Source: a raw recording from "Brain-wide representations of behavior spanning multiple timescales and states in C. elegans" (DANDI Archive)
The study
The authors image neurons across the head of freely crawling adult C. elegans while measuring locomotion and feeding with a separate camera, and ask how neurons represent behaviour, over which timescales, and how this depends on the animal's state.

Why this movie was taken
It is one of a collection of 38 worms, not chosen for what it shows; some animals, including this one, got one brief heat pulse. Young adult, NeuroPAL strain SWF702. Spots are neuronal nuclei, not identified here. Left: GCaMP (brighter when calcium rises) as recorded, turning with the head. Top right: the same, centred and rotated to hold the head roughly still. Bottom right: calcium-insensitive red nuclear markers, aligned alike; changes shared by both right panels are motion or focus. Infrared-laser heat pulse at about 16 s (about 10 °C for 1 s, gone within 3 s). 100 frames, 0.6 s apart, 0 to 59.57 s, from a recording of about 16 min. Pixels 0.36 µm. Maximum projection over depth, lightly smoothed: overlapping nuclei merge and fast movement smears them. Contrast is fixed; bleaching is uncorrected; the picture may be rotated or mirrored.

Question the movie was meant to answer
Does GCaMP signal in head neurons change over time, with the animal's movement or around the heat pulse, and if so where and for how long?

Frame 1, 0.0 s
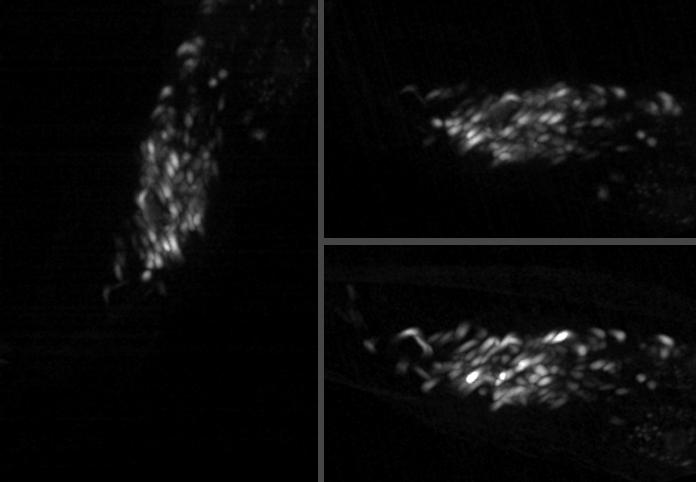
The worm's head ganglia, packed around the pharynx and nerve ring, form the main brain of this young adult. From other work, sensory neurons here respond to temperature, chemicals and touch, interneurons combine those inputs with behavioural state, and motor and command-like neurons set forward crawling, reversals, head bending and feeding. Many signal by graded potentials, with calcium entering through voltage-gated channels, so GCaMP follows activity over roughly a second or longer rather than resolving fast electrical events. The heat pulse at about 16 s will probe how a brief noxious stimulus, which usually provokes avoidance, changes this ongoing activity.

The animal is in its unstimulated baseline, but it is not resting: its speed record has it backing up from the start of the clip, at about 0.08 mm/s. Nuclei in both markers are drawn out into streaks and hooks, as expected if the head swings while this volume is collected. The nose probably lies toward the sparse nuclei, since the faint body outline widens away from them toward granular signal that is probably gut autofluorescence. GCaMP differs widely among nuclei: a cluster near the anterior end of the dense ganglia is bright, while the nuclei nearest the nose are clear in the red marker but faint in GCaMP. That mismatch could mean low calcium or simply weak GCaMP expression; one frame cannot separate them.

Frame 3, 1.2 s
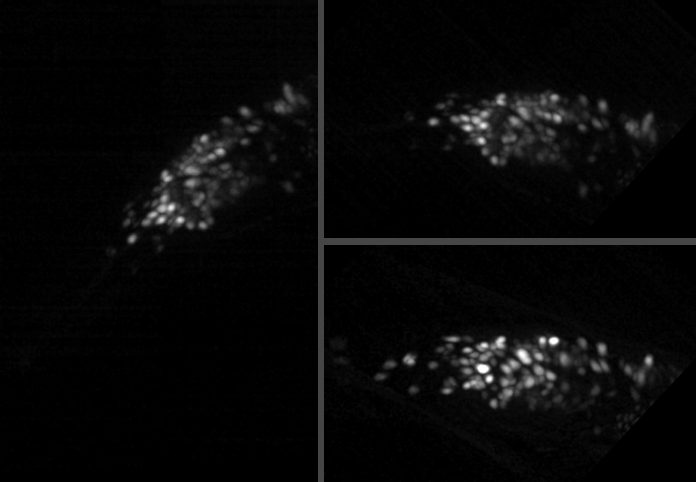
The worm is bending its head as it backs up, so its neck muscles are working within this 1.2 s. The ganglia turn by about 30 degrees, and at 0.6 s the posterior nuclei sit at an angle to the anterior ones before the axis straightens again. In other work, head motor neurons drive such bends by alternating dorsal and ventral muscle contraction; which cells act here cannot be told.

No separate calcium event stands out. The anterior cluster stays bright in GCaMP, and the nuclei nearest the nose stay faint despite a clear red marker, which favours a steady difference in expression or baseline calcium. Dimming of the posterior nuclei along one side appears in both channels, so it reflects tilt or focus. The nucleus-poor gap just behind the bright cluster is probably the nerve ring, where processes meet.

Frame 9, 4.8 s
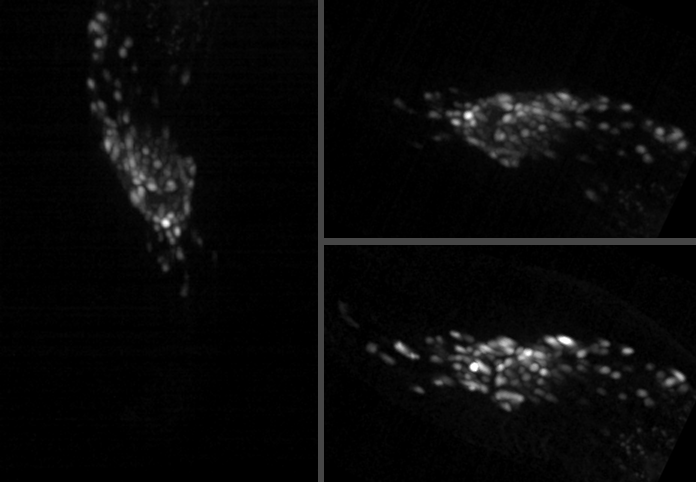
The worm makes a deep neck bend and then unwinds it, all before the heat pulse. From 2.4 to 3.6 s the head curls toward the side carrying a row of nuclei that runs back from the ganglia. By 4.8 s that bend has relaxed, and the tissue behind the ganglia curves slightly the other way. The row is probably the retrovesicular ganglion and anterior ventral cord, which would make the bend ventral. Alternating contraction of opposing muscles is the likely drive. The bends alone do not show direction here, but the animal's speed record has it moving backward throughout.

Two neighbouring nuclei just ahead of the nerve ring, about 3 µm apart, change places in GCaMP. The one with the strongest red marker shares the brightness at first and fades by almost half between 1.2 and 4.8 s, while its red signal stays strong. Its weakly red neighbour stands out from 3.0 s and stays bright through 4.8 s. The red marker shows no matching change at either, which favours opposite calcium changes, perhaps as the backward-crawling state becomes established, although overlapping nuclei could contribute. Most other GCaMP changes accompany bending and smear seen in both channels.

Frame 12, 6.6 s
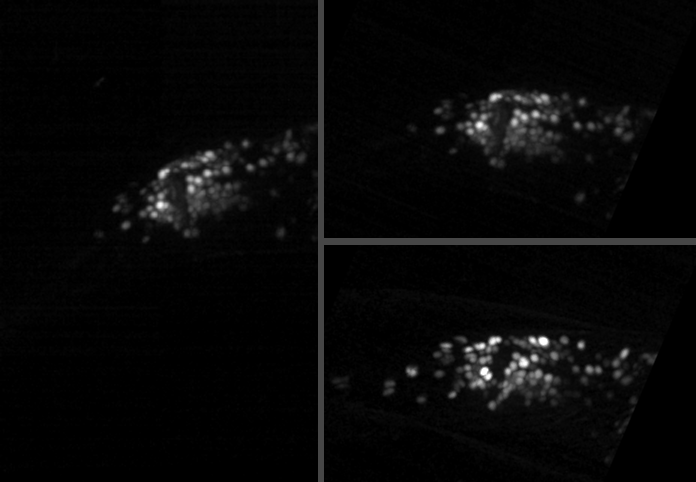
The worm is still backing up, and its bends now show it. A bend first curves the tissue well behind the ganglia at 5.4 s, reaches the ganglia by 6.0 s, and leaves ganglia and nerve cord nearly straight at 6.6 s, so the head turns after the body, as if drawn backward through the curve. In other work, forward crawling sends bends from head to tail, and reversals, promoted by AVA-type command neurons, send them the opposite way. Three volumes would be thin evidence alone, but the order agrees with the animal's speed record, which is backward from the start of the clip. The probable ventral row lies on the outside of the bend, which would make it dorsal.

The bright, weakly red nucleus ahead of the nerve ring keeps high GCaMP through this opposite curvature, so it does not simply follow bend direction; a reversal-related or tonic signal remains possible. Nuclei beside and behind the ring look brighter from 6.0 s, but both channels sharpen there as the tissue slows, so I would not call this activation. The nucleus-free band now resolves clearly, supporting its identity as the nerve ring.

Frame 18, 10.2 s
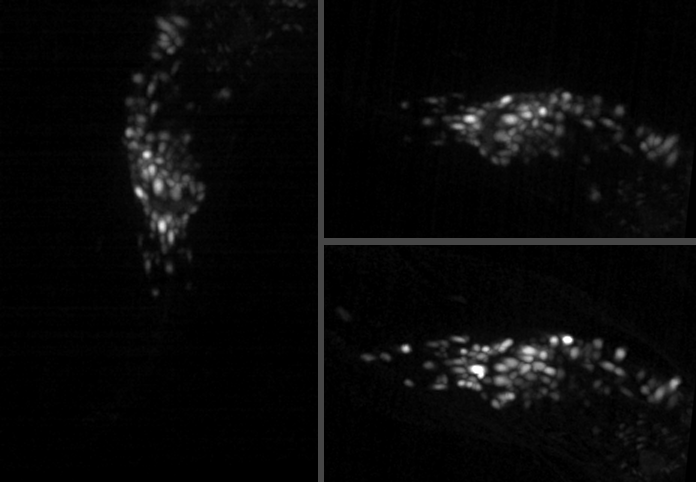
The worm keeps reversing, and a new body bend now runs from behind the head toward the nose. At 7.2 s the nuclei smear along the body axis, so the animal is sliding quickly lengthwise. The tissue behind the ganglia swings first, by 7.8 s. The ganglia sit in a deep bend by 8.4 s, and the nose region is still curled at 9.0 s after the tissue behind has begun to straighten. By 10.2 s that tissue curves the opposite way. This repeat of the tail-to-head order fits the backward speed recorded for the animal. The probable ventral row lies inside the first bend, making it ventral and the next one dorsal.

The GCaMP-bright, weakly red nucleus ahead of the nerve ring stands out less at 7.8 s but remains bright through both bends, as sustained reversal-related activity would predict; tonic activity fits too until a change of direction tests it. Its strongly red neighbour stays dim. A nucleus at the ventral edge of the ring is brighter than at 3 to 5 s, having climbed while the reversal continued, but overlapping red nuclei there make the size of that rise uncertain. Other nuclei beside and behind the ring keep roughly their earlier ranking.

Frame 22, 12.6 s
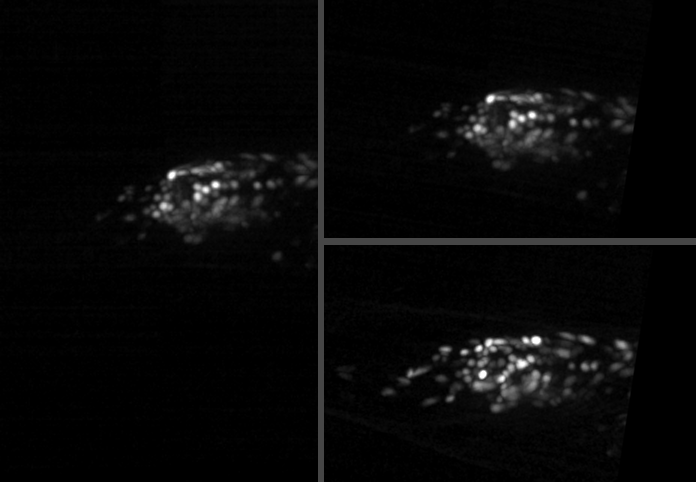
The worm is still reversing, and a third bend passes from behind the head toward the nose. The tissue behind the ganglia curves more deeply by 10.8 s, the ganglia swing into that curve by 11.4 to 12.0 s, and by 12.6 s the ganglia and anterior cord lie nearly in line, the head having turned by most of a right angle. The probable ventral row lies on the outside, so this is the dorsal bend predicted earlier. Such alternation suggests that the body-wall motor circuit is sustaining backward waves.

A nucleus at the ventral edge of the nerve ring becomes the most prominent in GCaMP, standing out from 10.8 s and strongest at 12.6 s, while the long-bright nucleus ahead of the ring loses prominence. This may be a calcium rise tied to the dorsal bend or the continuing reversal, but the red marker also sharpens somewhat at that edge, so focus or overlap may contribute. The blurred dorsal nuclei are smeared or tilted in both channels, not silenced. This shift precedes the heat pulse.

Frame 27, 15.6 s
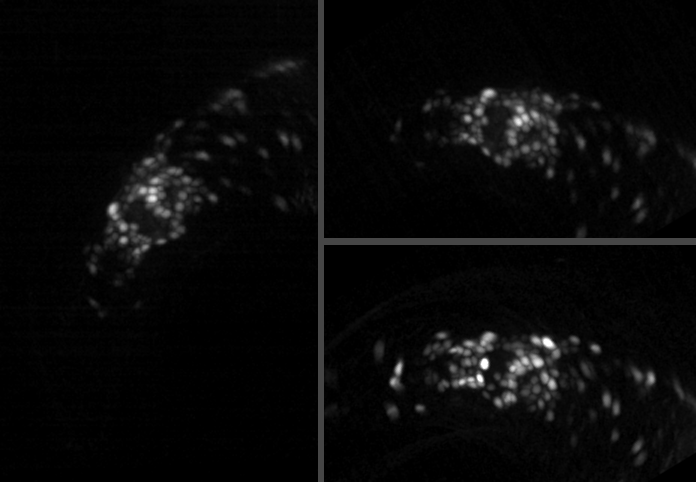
The worm ends its reversal and swings its head deeply dorsally as it changes direction. Tissue behind the ganglia curves ventrally from 13.2 s, and the bend deepens through 14.4 s, when the animal's speed record ends the reversal. By 15.0 s that tissue has swung back, and by 15.6 s the whole head arches dorsally, with the probable ventral row on the outside. In other work, reversals often end in a deep turn before forward crawling resumes (PMC7100941); this bend probably plays that part, though it is too fast here to show its direction of travel.

Calcium probably falls in the weakly red nucleus just ahead of the nerve ring. It is bright at 14.4 s, weaker at 15.0 s and about half as bright at 15.6 s, without any bright red nucleus there to explain the change. Coming as the reversal ends, this supports a reversal-related signal, although deep bending at 15.6 s could contribute. The ventral-edge nucleus stays prominent through the ventral bend, at its highest level so far at 14.4 to 15.0 s, which weakens the earlier link to dorsal bending. Several nuclei behind the ring are also bright by 15.0 s. All this precedes any visible effect of heat, so the pulse will meet an animal that has just stopped reversing.

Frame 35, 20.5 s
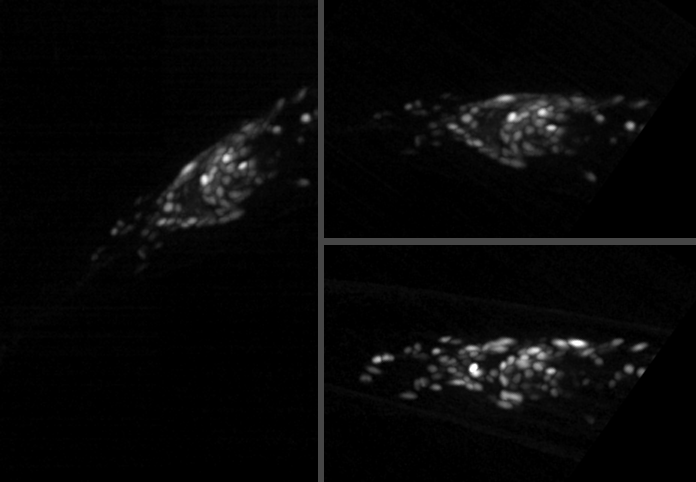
The heat drives the worm out of forward crawling and into an escape reversal. The dorsal bend persists at 16.2 s, the head swings far round by 16.8 s, and the neck unwinds by 17.4 s; the animal's speed record averages about 0.10 mm/s forward over 15 to 18 s. At 18.1 s every nucleus smears into a long streak in both markers, the fastest movement so far, and the record turns backward at 18.0 s. From 18.7 s the head is nearly straight, and by 20.5 s it is longer and narrower, so tissue deformation probably adds to motion smear. In other work, AFD and FLP neurons sense noxious heat in the head and trigger reversal (PMC3308950).

No brain-wide GCaMP surge follows. Instead GCaMP across the head drops by about 40% relative to red at 18.1 s and is back by 19.3 s. Two other heated worms dip with their own jerks, whereas ordinary smears here do not, so warming probably dims the indicator itself; heat may have reached this head nearer 18 s than 16 s. The weakly red nucleus ahead of the ring is faint from 16.8 to 19.3 s, a fall that began before this dip, and brightens again by 20.5 s as backing resumes. The nucleus just behind the ring, already prominent before the jerk, dips at 18.7 s and recovers by 20.5 s. The ventral-edge nucleus is still dimmer than at 15 s.

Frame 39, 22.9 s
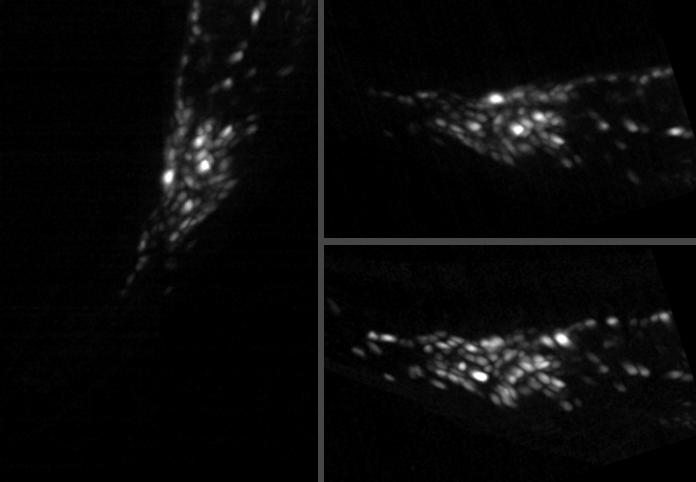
The worm keeps reversing after the heat-evoked burst, sending a ventral bend from the neck toward the nose. Its head stays nearly straight and the nuclei crisp through 21.1 s, suggesting that the fastest escape movement has eased. By 21.7 s the cord behind the ganglia curves ventrally, with the probable ventral row on the inside. The ganglia swing into the curve by 22.3 s, and by 22.9 s they have turned by several tens of degrees. An omega turn usually starts at the head in other work, so this order favours a backward wave.

The nucleus just behind the nerve ring stays strongly bright in GCaMP, and two fainter neighbours persist through 22.3 s, making single-volume flicker unlikely. The weakly red nucleus just ahead of the ring gains about half again in GCaMP from 20.5 to 22.9 s while the red signal there stays low, so calcium is probably returning with the reversal. The ventral-edge nucleus also climbs, most clearly by 22.9 s, back to about its level at 15 s, without an equal red rise. Since it was this bright before the heat, ongoing backing explains it at least as well as escape does. About 6 s after the nominal pulse, elevated signal remains confined to a few cells.

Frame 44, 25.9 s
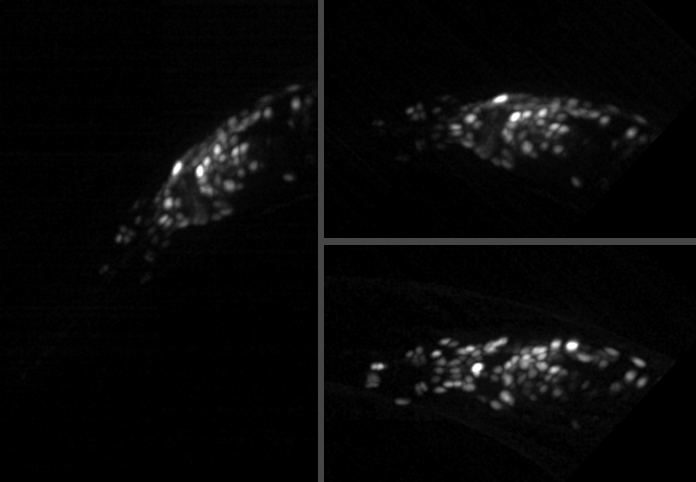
The worm probably continues its reversal, replacing the ventral bend with a dorsal one. The cord runs nearly straight at 23.5 s, then the tissue behind the ganglia curves dorsally from 24.1 s, with the probable ventral row on the outside. The ganglia follow mainly between 24.7 and 25.9 s, swinging the head by several tens of degrees. This again fits a backward wave, and the mostly crisp nuclei suggest steadier movement than in the heat-evoked burst, although true speed cannot be measured here.

The ventral-edge nucleus and the nucleus just behind the nerve ring keep high GCaMP through the change from ventral to dorsal bending, without matching prominence in the red marker. Neither simply follows bend direction; sustained reversal- or arousal-related calcium is possible, but so is a high baseline. Nearly 10 s after the pulse, well after the heat has gone, there is still no brain-wide rise, and since both nuclei probably were bright beforehand, their persistence cannot be credited to heat alone.

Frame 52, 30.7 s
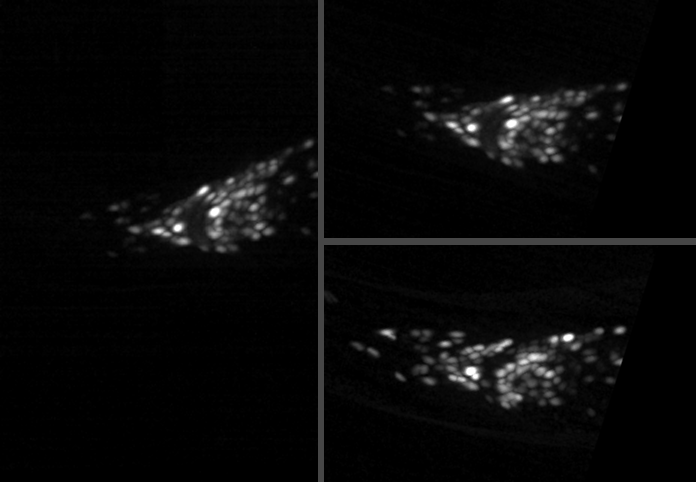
The worm stops reversing and crawls forward, and two neighbouring neurons exchange activity as it does so. The dorsal bend unwinds until the head is nearly straight at 27.7 s, when the animal's speed record ends the reversal; the record is then forward until 30.7 s, at only about 0.04 mm/s at first. A shallow ventral bend develops, with the probable ventral row turning from convex to concave by 30.7 s. The ganglia turn little after 27.7 s, whereas earlier bends replaced each other within a few seconds, as expected of this slower movement.

The strongly red nucleus just ahead of the nerve ring brightens in GCaMP from about 27.1 to 27.7 s and is nearly four times its 25.9 s level by 29.5 to 30.7 s, with the red marker strong throughout. Its weakly red neighbour, bright during the reversal, falls by about half over the same seconds. These are two cells, so one does not explain the other, and the pairing suggests activity linked to forward and backward crawling respectively. The strongly red cell stayed dim in the forward bout just before the heat, however, so forward movement alone is not enough. The ventral-edge nucleus weakens only slightly. The nucleus just behind the ring stays bright. All this comes more than 10 s after the heat, so a change of crawling state explains it better than warming.

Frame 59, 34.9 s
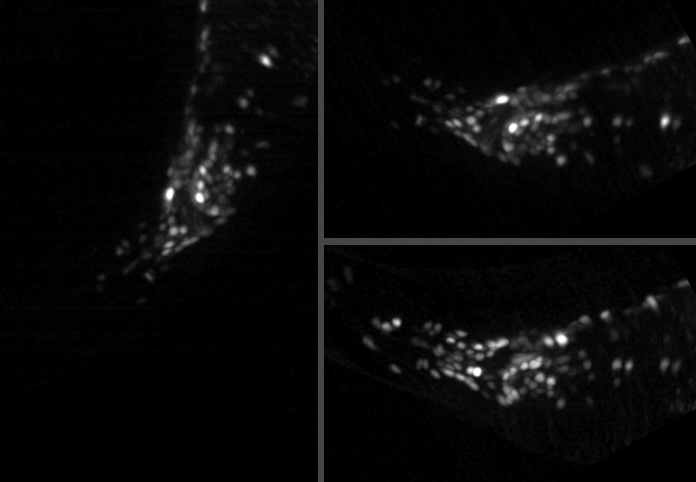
The worm switches from forward crawling back to reversal, which the animal's speed record dates to 30.7 s. The ganglia change direction little through 31.9 s. The tissue behind them then arches dorsally at 32.5 s, with the probable ventral row on the outside, and has reversed into a shallow ventral curve by 33.7 s. At 34.3 s this bend deepens along the cord, whose far nuclei smear, while the ganglia lag. By 34.9 s the cord is nearly straight and the ganglia have swung by several tens of degrees. That order again fits a tail-to-head wave.

The calcium exchange of the forward bout now reverses. The strongly red nucleus just ahead of the nerve ring falls to about half by 33.1 to 33.7 s and lower still by 34.9 s, although its red signal persists, favouring a real fall. Its weakly red neighbour recovers from 31.9 s and is nearly twice as bright by 33.7 s. This second, opposite exchange strengthens the idea that the two cells track crawling direction in opposite ways, though causation remains untested. The ventral-edge nucleus regains prominence more slowly, by 33.7 to 34.9 s. The nucleus just behind the ring stays bright, but it sits at the top of the display range, so modest changes there would not show.

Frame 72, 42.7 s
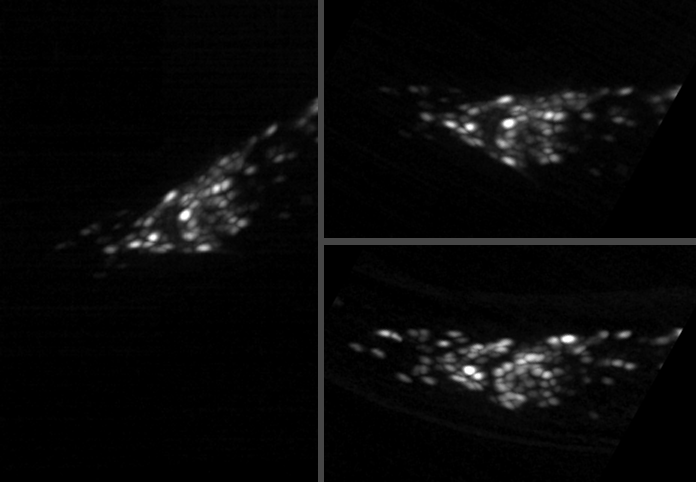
The worm finishes its reversal and crawls forward, and its neurons shift as they did in the earlier forward bout. The cord behind the ganglia arches dorsally at 37.3 s, with the probable ventral row on the outside, and the ganglia have swung to follow by 38.5 s, a tail-to-head order. The animal's speed record ends the reversal there and turns forward, averaging about 0.09 mm/s over 39 to 42 s. At 39.1 s the nose-side and edge nuclei smear while those behind the ring stay crisp, so the front of the head moves on its own at the switch. After that the head turns only gradually and the dorsal curve flattens.

The strongly red nucleus just ahead of the nerve ring is dim through 38.5 s, doubles in GCaMP by 40.3 s and stays high, although its red marker was bright throughout, favouring a real calcium rise. Its weakly red neighbour fades over the same 2 s. This repeats the 28 to 31 s exchange, strengthening a link to crawling direction rather than heat. The ventral-edge nucleus keeps strong GCaMP through 38.5 s, then weakens by 41.5 to 42.7 s, lagging the switch. The nucleus just behind the ring stays bright. A dorsal-edge nucleus and a pair behind the ring are also brighter by 41.5 to 42.7 s with little red change, so they may join the forward state.

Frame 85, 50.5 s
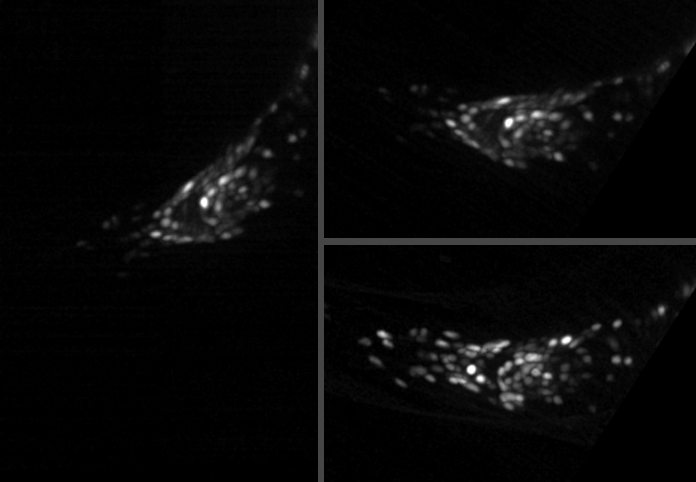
The worm ends its forward run and backs up again, and a small group of neurons switches with it. The ganglia turn gently through 46.9 s while the cord behind them curves ventrally; the animal's speed record starts the reversal at 46.3 s. The ganglia then swing by about 30 degrees by 48.1 s, and a second, deeper ventral bend appears in the cord by 50.5 s. That cord-before-ganglia order fits a tail-to-head wave, though the swings are fast relative to the sampling.

The strongly red nucleus just ahead of the nerve ring stays GCaMP-bright through 45.1 s, begins to dim at 45.7 s and is faint by 49.3 s, while its red marker stays strong, so calcium probably falls, starting about when the run ends. Its weakly red neighbour, faint late in the run, recovers from 48 s. The ventral-edge nucleus, weak from 45 to 49 s, partly regains prominence by 50.5 s, again later than the switch. A dorsal-edge nucleus rises through the run, peaks at about 45 s and loses half its signal by 48.1 s with steady red; a pair behind the ring also fades after 46 to 47 s. Both rises therefore belong to the forward run, though overlap makes the pair less certain. The nucleus just behind the ring stays bright.

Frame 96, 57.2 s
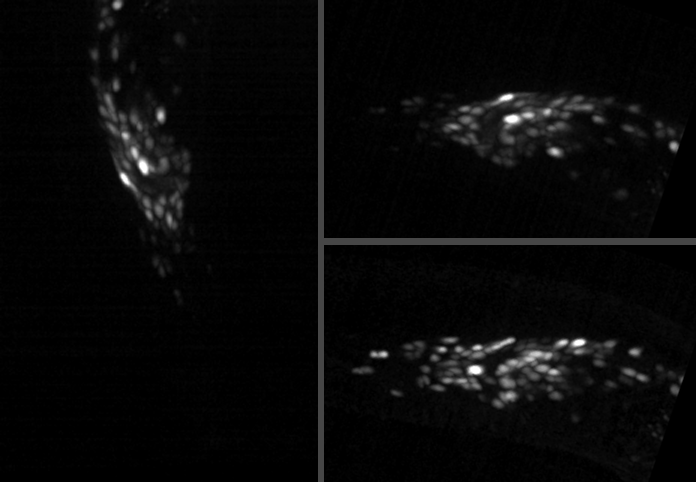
The worm is probably backing up again, with its body-wall motor circuit sending alternating bends from the cord toward the nose. The ventral bend of 50.5 s passes into the ganglia by 51.7 s. The cord curves dorsally at 53.0 s and the ganglia follow by 54.2 s. The cord bends ventrally at 54.8 s, the ganglia swing far round by 56.0 s, and the probable ventral row is convex again at 57.2 s. This repeated cord-before-ganglia order strengthens the earlier reversal reading.

The ventral-edge nucleus regains strong GCaMP by 53.0 s and keeps it through both bend directions, while the nucleus just ahead of the nerve ring stays dim despite its strong red marker. The pair thus returns to its earlier reversal pattern, about 40 s after the heat, supporting a link to behavioural state. The nucleus just behind the ring stays bright. One nucleus at the rear dorsal side of the ganglia brightens by 56.0 to 57.2 s; its red signal sharpens slightly too, so a calcium rise is only a candidate.

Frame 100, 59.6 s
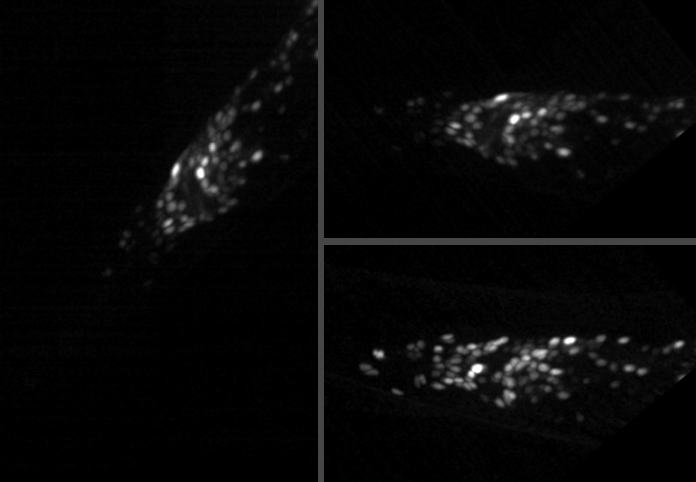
The worm continues backing up, as its speed record confirms, passing its dorsal bend from the cord into the head. At 57.2 to 58.4 s the cord behind the ganglia curves dorsally, with the probable ventral row on the outside. The ganglia then swing by several tens of degrees and lie nearly in line with the cord by 59.6 s, again a tail-to-head order.

The calcium pattern holds through this bend: the ventral-edge nucleus and the nucleus just behind the nerve ring stay bright in GCaMP, while the strongly red one just ahead of the ring stays dim. The rear dorsal nucleus peaks at 57.2 s and has lost about a fifth of its signal by 59.6 s with little red change, so it looks like a genuine calcium transient of a few seconds.

Over the minute, the clearest GCaMP changes are opposite shifts in two neighbouring nuclei just ahead of the ring, lasting several seconds and following crawling direction. The heat interrupted forward crawling and was followed by a fast reversal, but by no visible brain-wide surge; one pulse delivered just after a reversal had ended cannot exclude smaller heat responses.

